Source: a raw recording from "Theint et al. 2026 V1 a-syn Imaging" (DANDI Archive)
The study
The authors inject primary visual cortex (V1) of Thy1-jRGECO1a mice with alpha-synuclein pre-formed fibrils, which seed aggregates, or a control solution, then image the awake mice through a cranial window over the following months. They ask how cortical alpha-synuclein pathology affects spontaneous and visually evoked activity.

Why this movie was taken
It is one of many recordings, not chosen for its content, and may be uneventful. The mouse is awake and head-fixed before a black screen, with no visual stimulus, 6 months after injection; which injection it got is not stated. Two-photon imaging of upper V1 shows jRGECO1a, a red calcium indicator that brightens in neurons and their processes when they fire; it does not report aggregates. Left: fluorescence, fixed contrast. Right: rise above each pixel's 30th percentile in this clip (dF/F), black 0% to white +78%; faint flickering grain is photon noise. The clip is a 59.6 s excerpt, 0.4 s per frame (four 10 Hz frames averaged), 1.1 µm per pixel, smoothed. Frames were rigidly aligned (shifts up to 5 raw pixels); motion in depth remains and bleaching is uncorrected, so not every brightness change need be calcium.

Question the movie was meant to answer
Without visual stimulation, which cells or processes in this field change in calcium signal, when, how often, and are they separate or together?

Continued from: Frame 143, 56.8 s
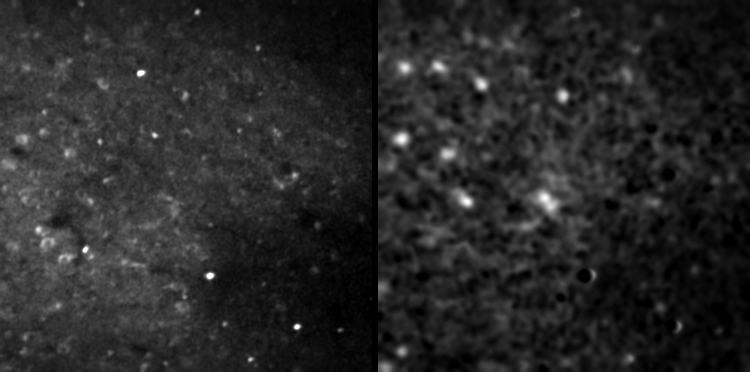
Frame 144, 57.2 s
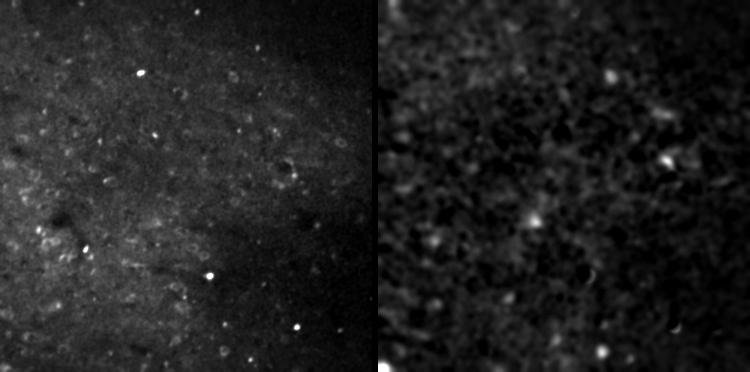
The eight-site co-activation ends within one frame. By 57.2 s the upper-left and central sites are at or near baseline, while focus-sensitive landmarks are almost as they were at 56.8 s. Several of the somata keep faint outlines in place at a fraction of their brightness, so a shared end to firing fits better than the plane moving back. The speed is compatible with that: mean half-decays of 0.11–0.18 s have been reported in V1 of anaesthetised Thy1-jRGECO1a mice [PMC6181368], so a brief burst can largely clear in 0.4 s. Neuropil falls only partly, so some shared input may persist. The far-right neuron is sharp again but not raised, so it is probably silent.

A few separate sites take over. The neuron at the extreme lower-left corner, only weakly raised before, saturates as it did at 30.8 and 41.2 s, making it a likely repeat firer, although the field edge cuts it. Two ring-shaped somata, one in the upper right and one near the lower edge, rise from near baseline in one frame, probably by firing. The bright central site lies below and left of the earlier pair, so it is probably a different cell or process. The spot bordering the right vessel could be edge movement or the site raised there at 42.8 s.

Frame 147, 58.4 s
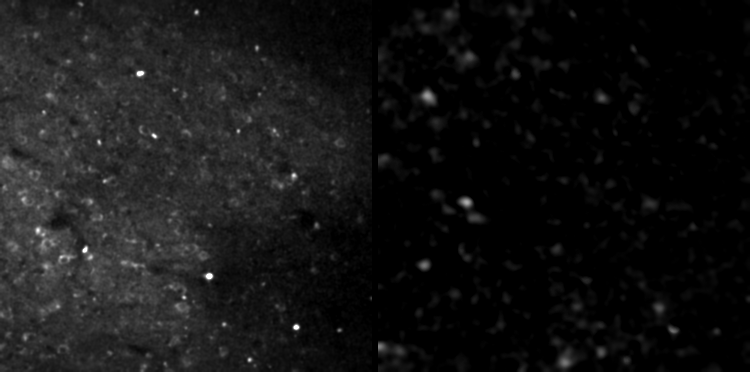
The network returns to turn-taking, clearest in two neighbouring somata right of the left vessel, before neuropil activity falls sharply. One soma rises at 57.6 s, peaks as a distinct ring at 58.0 s and leaves a weak remnant by 58.4 s, when the cell just above and to its left brightens. This staggering suggests separate bursts, not one shared volley. A ring-shaped soma beside the bright body below centre is raised mainly at 57.6 s, and a few upper-left sites follow, one strongest at 58.4 s.

The extreme lower-left corner neuron drops from saturation to a weak remnant by 57.6 s, again a fall within one frame, as calcium clearance after a brief burst allows.

At 58.4 s neuropil falls about 3% below baseline almost everywhere, from about 6% above it one frame earlier, while many rings remain visible and focus-sensitive landmarks hold steady. Simple defocus is therefore insufficient and shared input has probably lapsed. The drop is too abrupt for bleaching. Slightly altered gaps by the right vessel leave room for small tissue movements there.

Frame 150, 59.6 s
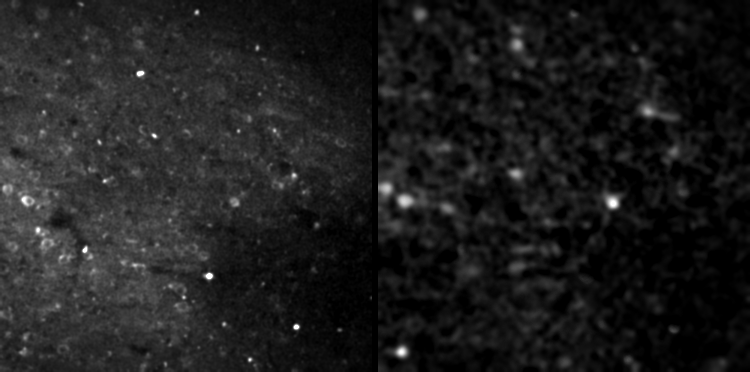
The network climbs out of its brief lull, with several neurons rising together as the clip ends. At 58.8 s neuropil is still mostly below baseline. One upper-left soma stays raised through 59.2 s, probably through repeated spiking, but is lost in the haze by 59.6 s, while the soma right of the left vessel is quiet by 58.8 s.

A left-edge soma and one right of centre both rise weakly at 59.2 s and strongly at 59.6 s as sharp, brighter rings, so firing explains them better than focus. A second left-edge soma joins at 59.6 s. A small soma in the lower left is raised at 58.8 s, dips, then peaks again. It lies about 25–30 µm from the extreme corner neuron that saturated at 57.2 s, which stays quiet now, so these are two different cells; this one was also raised at 0.0 and 55.2 s. With the haze returning across the left and centre, shared input is plausible, though chance overlap remains possible.

The upper-right streak could be a dendrite or tissue entering focus. The elongated site below centre, raised at 58.8–59.2 s, is a soma with a fixed outline that also brightened at 30.0 and 35.6 s, and the plane is steady, so it probably fired again. The bands there at 59.6 s could be movement.

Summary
In this patch of V1, neurons receive shared and local input through the neuropil. When they spike, calcium enters and jRGECO1a brightens; as pumps clear the calcium, the signal falls. Without a stimulus, the network mostly alternated between lulls and sparse firing, with single somata taking turns. A left-edge neuron fired a small burst at 2.4 s and a large one peaking at 4.0 s, when a neighbour about 85 µm away also peaked. About eleven somata were active together at 8.8 s, and parts of that group rose again at 19.2 and 23.2 s. Looser, staggered clusters followed at 29.6–31.2, 49.6–51.6 and 53.2–55.2 s. About eight sites rose at 56.8 s, and several neurons rose as the clip ended. Near-silence came at 1.6, 28.8, 34.4, 36.8 and 47.6 s. Neuropil swung by up to about 10–12% and did not follow focus, so much of it probably reflects shared input. Tissue moved in depth mainly at 8.4–8.8 and 56.0–56.4 s; the peaks at 8.8 and 56.8 s came as it was returning.

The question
The movie answers this partly. Separate, brief somatic events dominate, clearest at 34.8 and 44.4 s. The soma above and right of the left vessel rose at 3.2–4.0, 15.6–16.4, 27.6, 30.0–30.4, 50.0 and 53.2 s. The far-right soma rose at about 0, 8, 14, 35 and 41 s. Two lower-left cells must be kept apart: one at the extreme corner (30.8, 41.2, 57.2 s) and one just inside it (0.0, 55.2, 58.8, 59.6 s). Co-activation is best supported at 8.8 s, where the count slightly exceeds what independent firing usually gives, and by the repetition at 23.2 s. It is likely at 56.8 s and possible at 30.0, 53.2 and 59.6 s, where chance overlap remains possible. Movement limits exact event counts, 0.4 s frames cannot show spike synchrony, and processes were rarely separable from somata. With the injection unknown, nothing here bears on pathology.

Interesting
1. A minority of neurons fired repeatedly at irregular intervals, including the two above, a soma right of the left vessel, one beside the brightest compact body and one in the lower right, while most sites rose twice or less. They could be more excitable or more strongly driven. I am fairly sure of the repeats, but not of the cause. Longer recordings with depth tracking, or targeted patching, would test whether the bias persists.

2. A few somata rose together at 8.8, 19.2 and 23.2 s, and two cells flanking the left vessel at 27.6 and 44.0 s. Recurring co-active groups are known in spontaneous mouse visual cortex [PMC8376248]. The 8.8 and 56.8 s groups, which share no cell, each followed the largest depth movement, so the animal may have stirred and arousal may have recruited them. My confidence is moderate for the recurrence and low for the link to movement. Pupil and running measurements, longer recordings and a calcium-independent reference fluorophore would help.

3. Several very bright compact bodies persisted through lulls and bursts, changing mainly when focus shifted. They could be indicator in lysosomes, as shown for jRGECO1a in mouse V1 [PMC4846379], or autofluorescence; I am confident they are persistent, not of their identity. Spectral imaging, uninjected and indicator-negative controls, and LAMP1 staining could separate these; phospho-synuclein staining would test any link to aggregates.

